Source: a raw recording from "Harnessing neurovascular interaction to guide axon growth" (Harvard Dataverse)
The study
The authors grow microvessels from human brain endothelial cells (hCMEC/D3, unlabelled) and GFP-labelled human brain pericytes in a collagen/hyaluronan gel inside a microfluidic device, as part of work on vessels and axons. This assay concerns vessel barrier function; no neurons are described in it.

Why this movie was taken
It is one of many stage positions recorded for the barrier assay, apparently a pilot (device 5, about day 6 by file dates; culture condition unknown). 4-kDa FITC-dextran is perfused through the gel, outside the vessels; no thrombin is listed. A single confocal plane is shown in grey: GFP and dextran share this 488 nm channel, so bright cells and diffuse dye are not separated. A dye-excluding cell or lumen would look dark; the field need not contain a lumen. 1.24 µm/pixel; 203 frames over 132.8 min, joined across pauses; step 30 s, about 40 s from frame 128. Pump rate by file name: unknown at first, 1 µL/min from frame 67, 3 µL/min from frame 128. Perfusion onset is unrecorded. Contrast is fixed (gamma 0.7), the detector saturates in parts of some frames, and images are not registered. Abrupt view changes (frames 125, 126, 194, 195, 198-201) and horizontal seams are artefacts.

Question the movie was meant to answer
How does fluorescence in the gel, and in any vessel lumen in this plane, behave over time during dextran perfusion?

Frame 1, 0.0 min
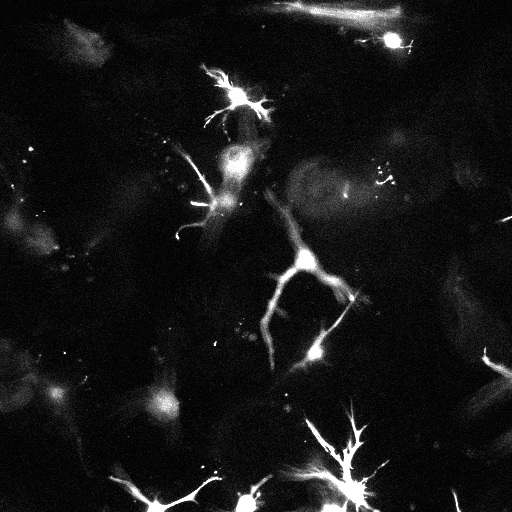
This gel is a model of the brain microvessel wall. Unlabelled endothelial cells assemble into tubes, while GFP-labelled pericytes live in the collagen/hyaluronan matrix and can settle on those tubes. In brain capillaries, endothelial tight junctions restrict leakage between cells, and pericytes help maintain that barrier. The experiment challenges it from outside: 4-kDa FITC-dextran, small enough to move readily through a porous gel, should fill the matrix, while a sealed lumen should stay dark and a leaky one should fill.

At the start the matrix between cells is almost without signal, so little or no dextran has reached this plane and nearly all the fluorescence must be pericyte GFP. The pericytes are spread in three dimensions: several have compact bodies with long, branched processes gripping the matrix, and two near the centre meet at their process tips. Hazy bodies are probably pericytes above or below the plane. The faint, broad rounded profile right of centre could be a thin pericyte sheet over a vessel, but it could equally be an out-of-focus cell. Scattered puncta are probably cell fragments or membrane left by retracting processes. No lumen can be identified, because without dye outside it, an empty tube looks just like empty gel.

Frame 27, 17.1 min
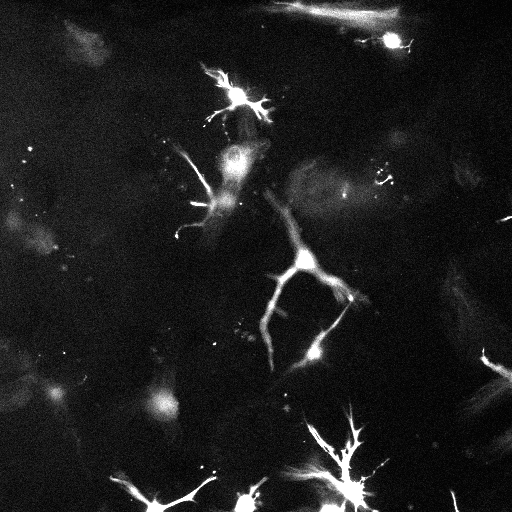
Dextran is probably now entering this plane from one side, as a gradient through the matrix. The gel stays almost without signal for roughly the first 8 minutes. A weak, diffuse haze then builds from about 11 minutes, strongest around the puncta on the left and fading toward the central pericytes, while the far side stays dark. The pericytes do not brighten with it, which argues against a general rise in detection. A 4-kDa dextran typically diffuses a few hundred micrometres through dilute gel in several minutes, so diffusion alone could give this slope, though slow flow may help carry it.

The faint elongated body beside the branched pericyte sinks into the haze. Probably its weak GFP no longer stands out, because dye has filled the gel around it; a small focus shift could also contribute.

The pericytes hold their shapes and contacts. No clear dark, dye-excluding lumen has appeared, so barrier function cannot yet be judged.

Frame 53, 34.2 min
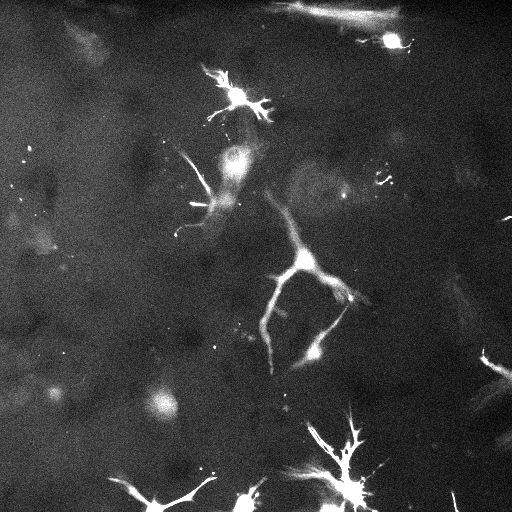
Dextran now fills much of the matrix, and it has begun to reveal objects that exclude it. The haze rises steadily on the left and spreads past the central pericytes to the far side, which stays dimmer, so dye is still arriving faster than it evens out. The pericytes do not brighten in parallel, which supports dye entry over a detection change.

Against this background, soft dark patches tens of micrometres across emerge, one near the left puncta from about 20-23 min and a clearer one beside the branched pericyte's long process. They stay put as the gel around them brightens, so they are probably unlabelled endothelial cells or parts of vessels, partly out of plane. Solid cells and sealed lumens would look alike here, and none shows a resolved wall. The rounded profile right of centre has not become a dark hole, so it gains no support as a vessel.

The pericytes largely keep their shapes, with only small changes in fine processes.

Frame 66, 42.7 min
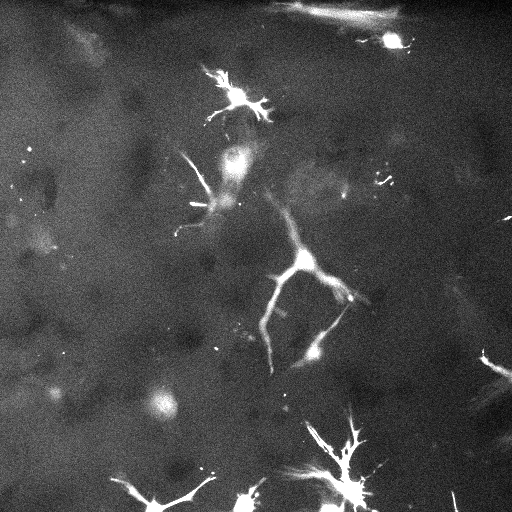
Dextran keeps entering the matrix at much the same pace as in the previous interval. The near side gains dye as fast as before and the far side somewhat faster, so the far side now holds nearly half of the near-side load rather than about two-fifths. The absolute difference between the sides still widens slightly, so supply continues to outpace the flattening of the gradient by diffusion.

The brighter gel now outlines more dye-excluding objects. The patch by the left puncta resolves into a slit roughly 15 by 45 µm, and softer dark spots stand out between the branched pericytes and near the lower cells. The slit's elongated shape fits a spread endothelial cell or a short tube segment, but no wall or continuous path shows it is a lumen. Its interior has not filled relative to the gel. That shows persistent exclusion, not barrier function, because an intact solid cell would also stay dark.

The rounded profile right of centre fades into the haze, as weak GFP would against rising dye. Some fine puncta near the pericyte tips dim by the end, so a slight focus shift may contribute here and to the sharper slit. The pericytes' main processes and contacts hold.

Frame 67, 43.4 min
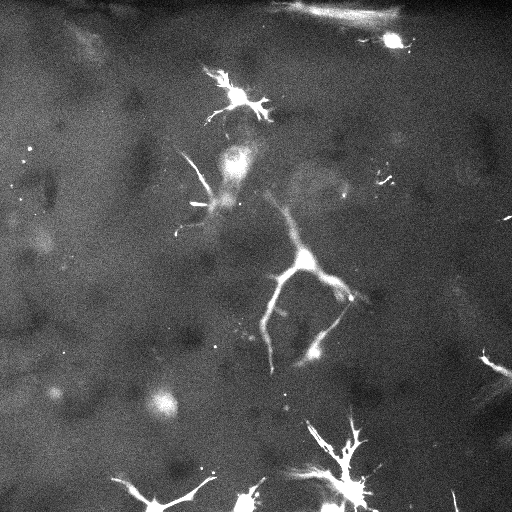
The matrix holds more dextran than in the previous frame because recording paused here for about five minutes while dye kept arriving. The near side gains roughly a sixth and the far side about a quarter. Spread over the pause, the far-side rate matches that before it and the near-side rate is somewhat lower, so the step is continued loading rather than a burst. The listed pump rate becomes 1 µL/min at this join, and one step across a pause cannot show what that did.

Soft dark patches inside the loop formed by the two touching pericytes, below that pair, and on the far side are easier to see. Their signal relative to the gel around them is almost unchanged, so they are probably the same unlabelled endothelial cells or vessel parts with more dye around them, not new growth. None has a continuous wall or a filling interior, so barrier function remains untested.

Some fine pericyte tips and puncta change sharpness, which fits a slight focus shift, and the rounded profile right of centre is a little easier to see for probably the same reason. The pericytes keep their shapes and contact.

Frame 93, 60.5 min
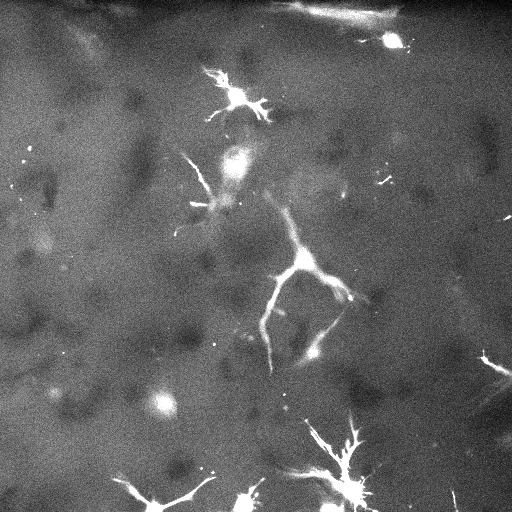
Dextran keeps loading the matrix on both sides. Over about 13 minutes of recorded time the near side gains about a third and the far side about half again. The absolute difference between the sides stays almost constant, but relative to the growing load it shrinks, with the far side going from about half to nearly two-thirds of the near-side level. The near-side rate is a little lower than before the pump rate is listed as 1 µL/min and the far-side rate is unchanged, so there is no surge. That fits mainly diffusive spreading from a continuing source, though slow flow cannot be excluded.

As dye reaches the far side, excluding objects there stand out more: an elongated patch near that edge, and smaller ones around the pericyte fragment. Those inside the pericyte loop and below it also persist. They are probably unlabelled endothelial cells or collapsed or short vessel segments. Their signal relative to nearby gel stays the same, so none is filling, but without a resolved wall around a lumen this shows exclusion rather than barrier function.

The rounded profile right of centre almost merges with the haze, as weak, steady GFP would against rising dye. The pericytes keep their main shapes. The thin process joining the touching pair looks fainter at its tip, but other fine tips also soften, so focus drift is likelier than retraction.

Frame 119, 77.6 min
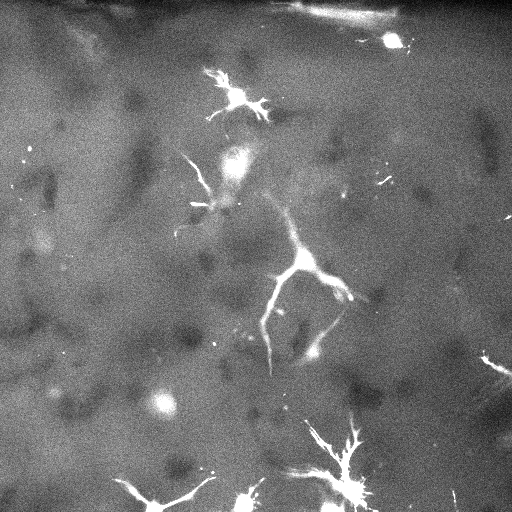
Dextran continues to load the matrix steadily. The near side brightens by nearly a fifth and the far side by about a third, with no surge, and a near-to-far slope remains. The supply is therefore probably still raising the dye level while diffusion spreads it.

The excluding objects stay in place and stand out more as their surroundings brighten, including the slit by the left puncta, the long patch near the far edge and the one inside the pericyte loop. Small dark gaps also become clearer beside the thin-armed pericyte. Their signal keeps the same proportion to nearby gel, so none is filling. Monolayers of this endothelial line pass 4-kDa dextran at about 7 µm/min [PMC3623852]. At that permeability even an intact tube 40 µm wide should fill within a few minutes unless its lumen is flushed. Lasting exclusion is therefore easier to explain by solid cells or cell clusters than by lumens, although a much tighter wall is possible. One dark streak abuts the upper pericyte's process tips, possibly a pericyte-endothelial contact, though overlap in depth could also explain it.

The pericytes hold their main shapes and positions, so there is no sign of contraction or migration. The rounded profile fades further into the dye, still without a dark interior.

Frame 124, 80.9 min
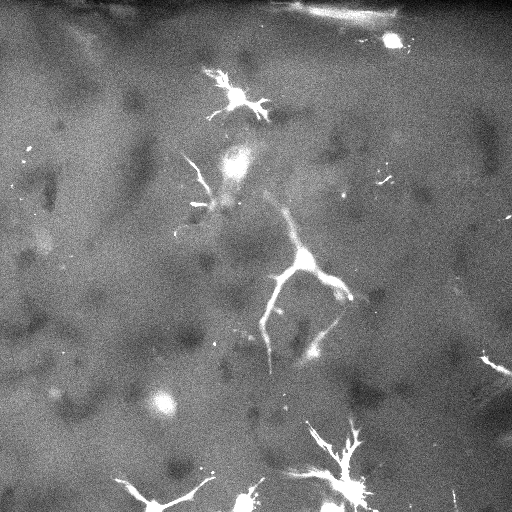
The matrix is still loading at the same slow pace as before. Over these two and a half minutes dextran rises by about 3% on the near side and 5-6% on the far side, which is hard to see frame by frame but continues the previous trend without a break. The near-to-far slope persists, now with the far side at nearly three-quarters of the near-side level, so supply still exceeds loss and the gel is neither steady nor at equilibrium.

The dye-excluding objects, including the slit by the left puncta, the patch inside the pericyte loop and the long one near the far edge, stay dark and in place. None fills, but with no wall resolved they still do not report on barrier function.

The pericytes keep their arms and contacts. From about 79.5 min the branched pericyte's long upper process looks fainter just behind its tip, while the far pericyte fragment looks crisper. Such mixed changes across separate cells fit a slight focus shift better than retraction.

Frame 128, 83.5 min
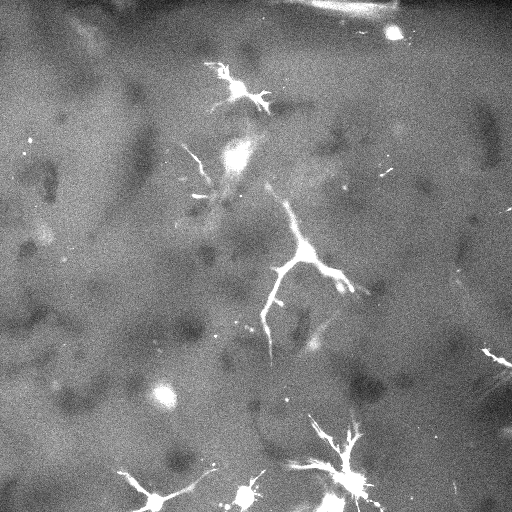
The matrix keeps taking up dextran across this interval, most of which is a recording pause of nearly nine minutes before the last frame. Over that pause the far side gains more than a tenth and the near side a little less, close to or slightly below the earlier pace. Loading therefore did not stop. The listed change to 3 µL/min coincides with this pause, too late to judge its effect.

The brief different view at 81.5 min is probably another depth of the same region: its cells differ, but the broad bright and dark pattern of the gel and the dim top margin match. The gel looks dimmer there, so brightness at different depths cannot be compared as dye level. When the usual plane returns it is displaced by about 7 µm.

The lower partner of the touching pericytes fades, and its thin connecting process almost disappears. The fading is already partial at 82.2 min, just after the view returns. The branched pericyte's upper tip and the hazy cell beside it sharpen at the same time, so a focus change is likelier than retraction or loss of contact. The main arms show no directed movement relative to one another.

The streak at the upper pericyte's tips and the patch below the pair look crisper, as would endothelial processes or vessel parts cut at a new depth. None fills or shows a closed wall, so leakage remains untested.

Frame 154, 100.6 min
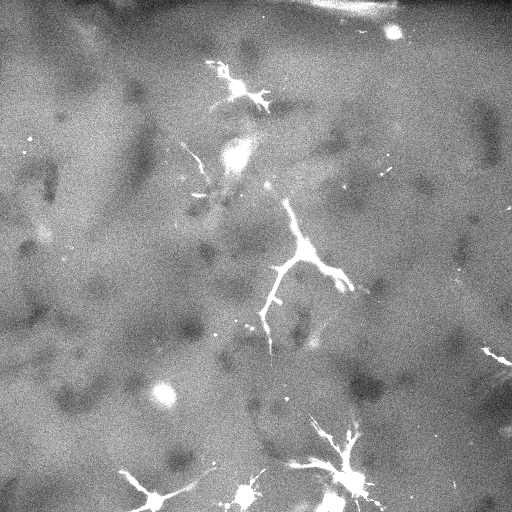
The matrix goes on taking up dextran under the listed 3 µL/min, at the same pace as before that change. The gel brightens gradually over these 18 minutes, the far side slightly faster than the near side, so the slope between them becomes shallower while the far side remains dimmer. No front or surge appears, so the higher pump rate has not visibly flushed dye through this plane; slow diffusion with continued supply still fits, with perhaps a small contribution from flow.

The excluding objects stay dark and in place, including the slit by the left puncta, the streak at the upper pericyte's tips and the long patch near the far edge. A few small dark spots become easier to see, one beneath the branched pericyte's body, probably endothelial cells or processes gaining contrast against the dye. None fills or shows a closed wall, so barrier function remains untested.

The branched pericyte's upper process gradually loses its link to the bead at its tip. Local thinning is possible, but the faint process inside its loop and an arm of the lower pericyte also fade, so slow focus drift is likelier. The cell bodies and main arms hold.

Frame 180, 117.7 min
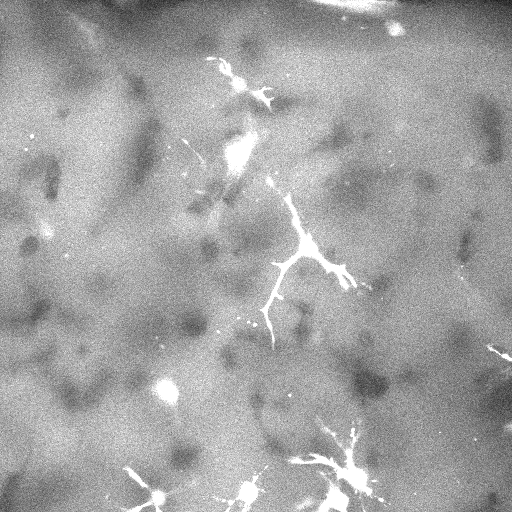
The matrix is still taking up dextran under the listed 3 µL/min. Over about 20 minutes of recorded time the gel brightens gradually by about a fifth on the near side and a quarter on the far side, which is now only slightly dimmer, and no front passes through. The rise quickens a little in the last several minutes, so supply exceeds loss by more than before. The upper pericyte's body dims meanwhile, arguing against a general detection gain.

The excluding objects stay dark, with the same signal relative to nearby gel as before. Paired streaks beside the hazy central pericyte become clearer, and a thin curved streak runs between small dark spots toward an arm of the lower pericyte. These could be endothelial processes or narrow vessel segments near pericytes, but contact is unproven. None fills or shows a wall around a lumen, so leakage remains untested.

The branched pericyte's upper process regains its link to the tip bead while arms of two lower pericytes fade, and the lower partner of the once-touching pair has disappeared from this plane. Such opposite changes favour slow focus drift over thinning or retraction, so the loss of the visible contact does not show that it broke. The whole field also shifts slightly together, so it is not migration.

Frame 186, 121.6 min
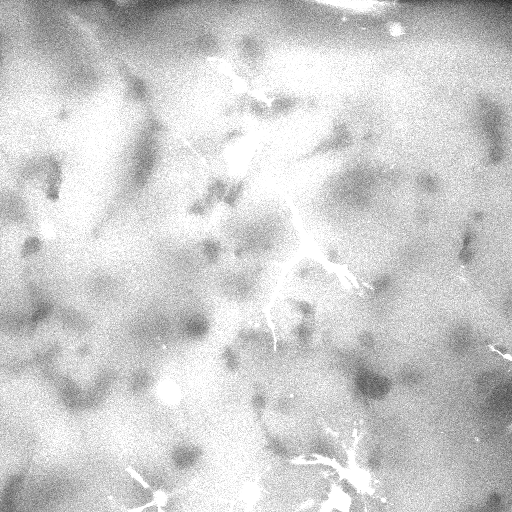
Dextran now surges into the matrix, the fastest loading so far. The rise begins abruptly at about 118 min and is roughly ten times faster than before. The near side climbs at a constant rate from the start, while the centre and far side begin more slowly and accelerate over the next two minutes. Within about two minutes the near side outdoes its gain of the previous interval. The increase is strongest around the upper central pericytes; even the dimmer top margin rises, by nearly half. The near-first order fits dye delivery better than a uniform gain step. Slow diffusion from a steady source should not do this. Another position in the same device brightens at the same moment, while a third does not, so a fresh pulse of dye or a change in flow upstream is likelier than a path opening in this patch of gel. Nothing here links it to the listed 3 µL/min.

The slit, the paired streaks and a tapered object near the upper centre still exclude dye. Interiors pale, but in strict proportion to the gel: the slit stays at about 0.6 of its surroundings and the patch below the former pericyte pair at about half. That fits dye above and below solid bodies, not filling; leakage remains untested because no lumen is resolved.

The branched pericyte's upper process vanishes into saturated gel, not by retraction; its other arms hold.

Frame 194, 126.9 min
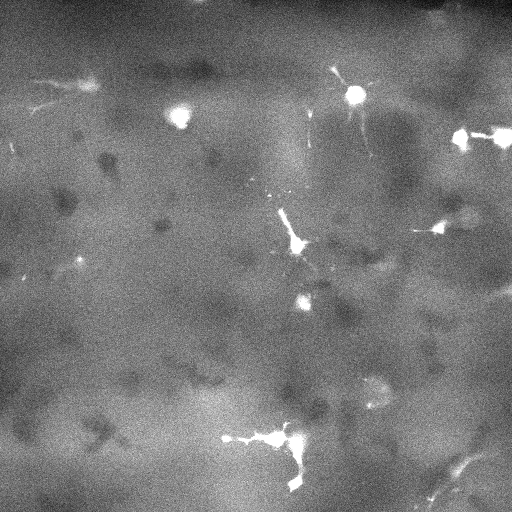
The surge carries on, but the two sides of the matrix finish at different times. The near side, most of which is not saturated, slows from about 122 min and is close to a plateau by 123.6 min. The far side started later, keeps rising, passes the near-side level measured by the left puncta, and is still gaining slowly at 126.2 min. The long-standing side-to-side slope has therefore gone and is even reversed in places. A plateau that arrives first near the source fits a step or pulse in delivery spreading through the gel. The centre is saturated and cannot show its final level.

A compact body roughly 40 µm across, above the lower branched pericyte, stays clearly dark as the gel around it brightens. Its fairly sharp edge fits a cell cluster or a vessel cut across. It pales, but keeps about half the signal of its surroundings throughout, so it is not filling; with no resolved wall, barrier function stays untested.

The central pericyte's arms vanish into the saturated dye rather than retracting. The last view is probably another depth of the same region, with different cells, so its dimmer gel is not washout and its compact pericytes are not cells that rounded up.

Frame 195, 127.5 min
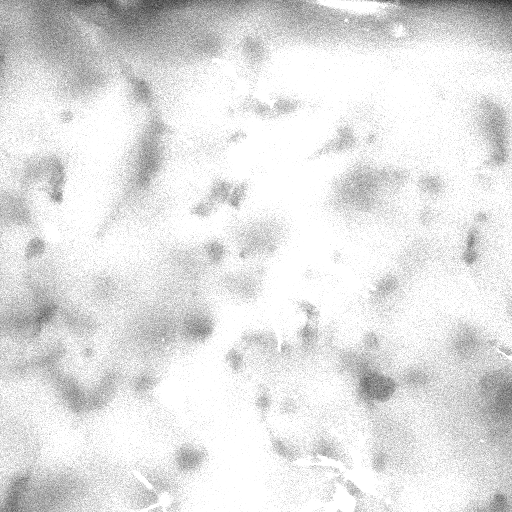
The matrix in the usual plane is still heavily loaded with dextran, so the jump from the previous frame is a return from another depth, not dye delivered within half a minute. Compared with the last frame of this plane, the far side has gained another 1% or so and the near side almost nothing, so the rise is nearly over. It also shows that the pulse has not washed out, and the top margin still receives or retains less dye. The saturated centre would hide further change.

The compact body above the lower branched pericyte remains the clearest excluder. The elongated object on the near side, the tapered one near the upper centre and many smaller rounded bodies also stay darker than the gel. They are probably unlabelled endothelial cells, clusters or vessel pieces. Many look pale, but they have kept their proportion to the surrounding gel through the surge, as expected from dye above and below rather than filling. None shows a wall around a lumen, so barrier function remains untested.

The lower pericytes keep their extended arms, with no sign of rounding up; the central ones remain masked by dye.

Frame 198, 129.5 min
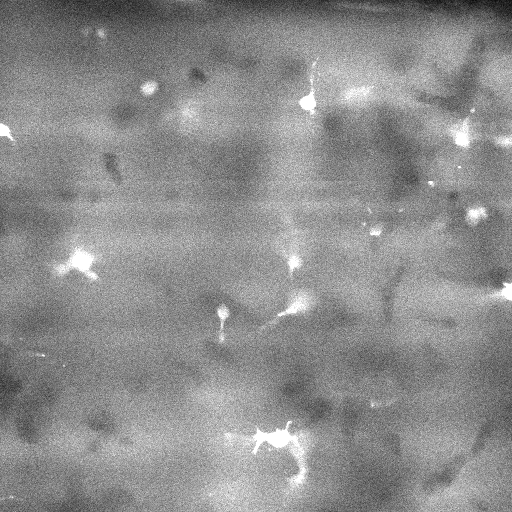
The matrix in the usual plane stays heavily loaded with dextran through 128.9 min. Both the less saturated near side and the top margin are unchanged to within about 1%, and the far side is level or marginally higher, so the pulse has neither begun to clear nor surged again. The compact body above the lower branched pericyte and the elongated near-side object still exclude dye, with no sign of filling, and the lower pericytes keep their arms.

The last view is probably another depth of the same region, so its dimmer gel is not clearance and its smaller, short-armed pericytes have not retracted. Several of the same cells can be recognised in the view at 81.5 min, and the gel around them is now more than twice as bright. The dextran has therefore spread in depth as well as across the usual plane. Soft elongated patches stand out dark against this haze. They may be unlabelled endothelial cells or vessel segments, but none shows a wall around a lumen, and two isolated views cannot reveal filling, so leakage remains untested here as well.

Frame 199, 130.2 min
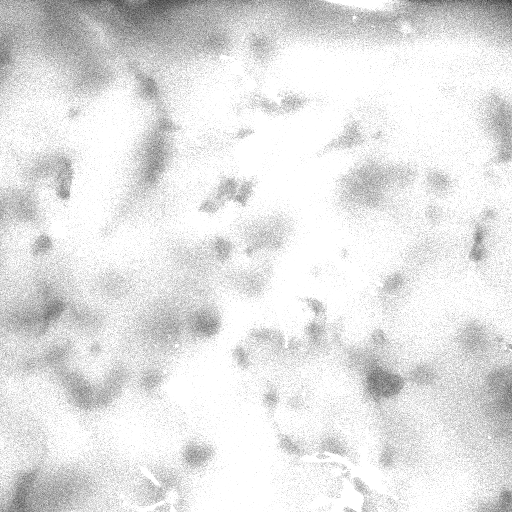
The matrix of the usual plane is still heavily loaded with dextran. This view is a return from another depth, so the apparent jump is not new dye delivery, and the pericytes have not been replaced. The unsaturated part of the near side is within about 1% of its level before the switch, so the pulse has plainly not washed out; saturation elsewhere would hide modest changes. The top margin still holds less dye.

The compact body above the lower branched pericyte stays the darkest excluder. Small or blurred bodies look paler, as expected if they fill less of the optical section and dye above and below adds light, so paleness alone is not leakage. Several small dark bodies lie against that pericyte's thin arms. They are possibly endothelial cells or vessel pieces it touches, though overlap in depth could look the same.

Both lower pericytes keep extended arms. No wall around a lumen is resolved, so barrier function remains untested.

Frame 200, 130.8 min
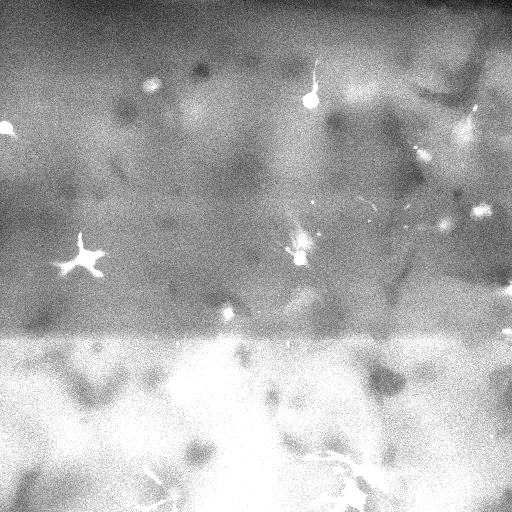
The matrix of the usual plane, still visible in the lower third of this frame, remains heavily loaded with dextran, with no sign of washout. The part above the seam is probably another depth of the same region, so its dimmer gel is not a clearance front and its pericytes did not arrive or change shape.

In the usual plane, the compact body above the lower branched pericyte still excludes dye, as sharply outlined as before. The pericyte's body and arms look at most slightly fuller, which a small focus shift would explain better than growth.

At the other depth, one pericyte is a short-armed star and another has a rounded body with a single process. Long dark bands, some of which appear to bend or join, run through the haze on the far side. Their shape suggests endothelial cords or vessel segments more than isolated cells do, but no wall or open lumen is resolved, so barrier function remains untested.

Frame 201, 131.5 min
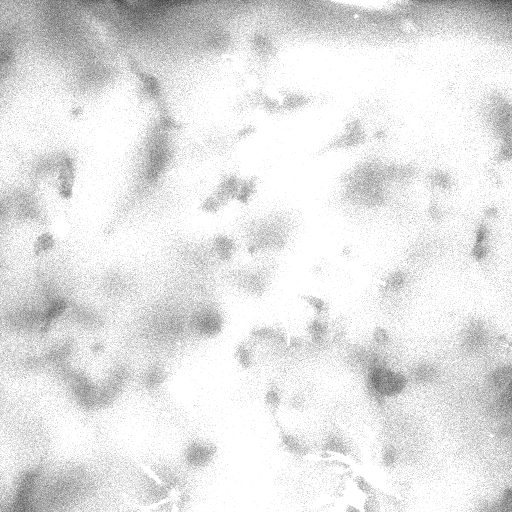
The matrix of the usual plane is still heavily loaded with dextran, about four minutes after the repeated jumps to another depth began. Most of the apparent change is this plane returning in full. Only the lower third can be compared directly with the previous frame, and there the dye level and excluding objects are nearly the same. Across the whole plane the near and far sides are within about 1% of their levels at 130.2 min, so no washout or new surge is visible, although saturation would hide modest changes.

The compact body above the lower branched pericyte stays dark with a firm edge, so it still excludes dye. That pericyte's arms look marginally thinner than a moment ago, with grey patches beside them, too small and quick a change to read as growth or retraction.

The near-side elongated object now reads as part of a beaded chain over 100 µm long, and a V-shaped excluder lies below it. These shapes are more suggestive of endothelial cords or vessel segments than of single rounded cells, but no walled lumen is resolved, so barrier function remains untested.

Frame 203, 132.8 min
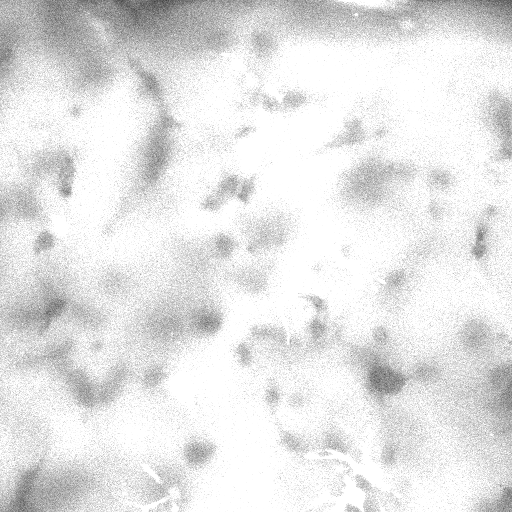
The matrix holds its heavy dextran load to the end of the recording, with no clear further rise or washout over these last 80 seconds. Where the gel is not saturated, both sides stay within about 1%, although saturation would hide slow change in the brightest gel. The top margin still holds less dye, so the gel has not evened out.

The compact body above the lower branched pericyte still carries only about half the signal of the gel around it, and the beaded chain and V-shaped object also still exclude dye, with no measurable softening or filling. The pericytes show no rounding or retraction.

Overall, this field records slow, continuous dextran loading of the gel, then a late surge to a plateau. Unlabelled objects persistently exclude the dye, probably endothelial cells or vessel pieces. They keep the same proportion of the surrounding signal even through the surge, so none fills, but no walled lumen was resolved, so the movie cannot say whether a vessel barrier was tight or leaky.

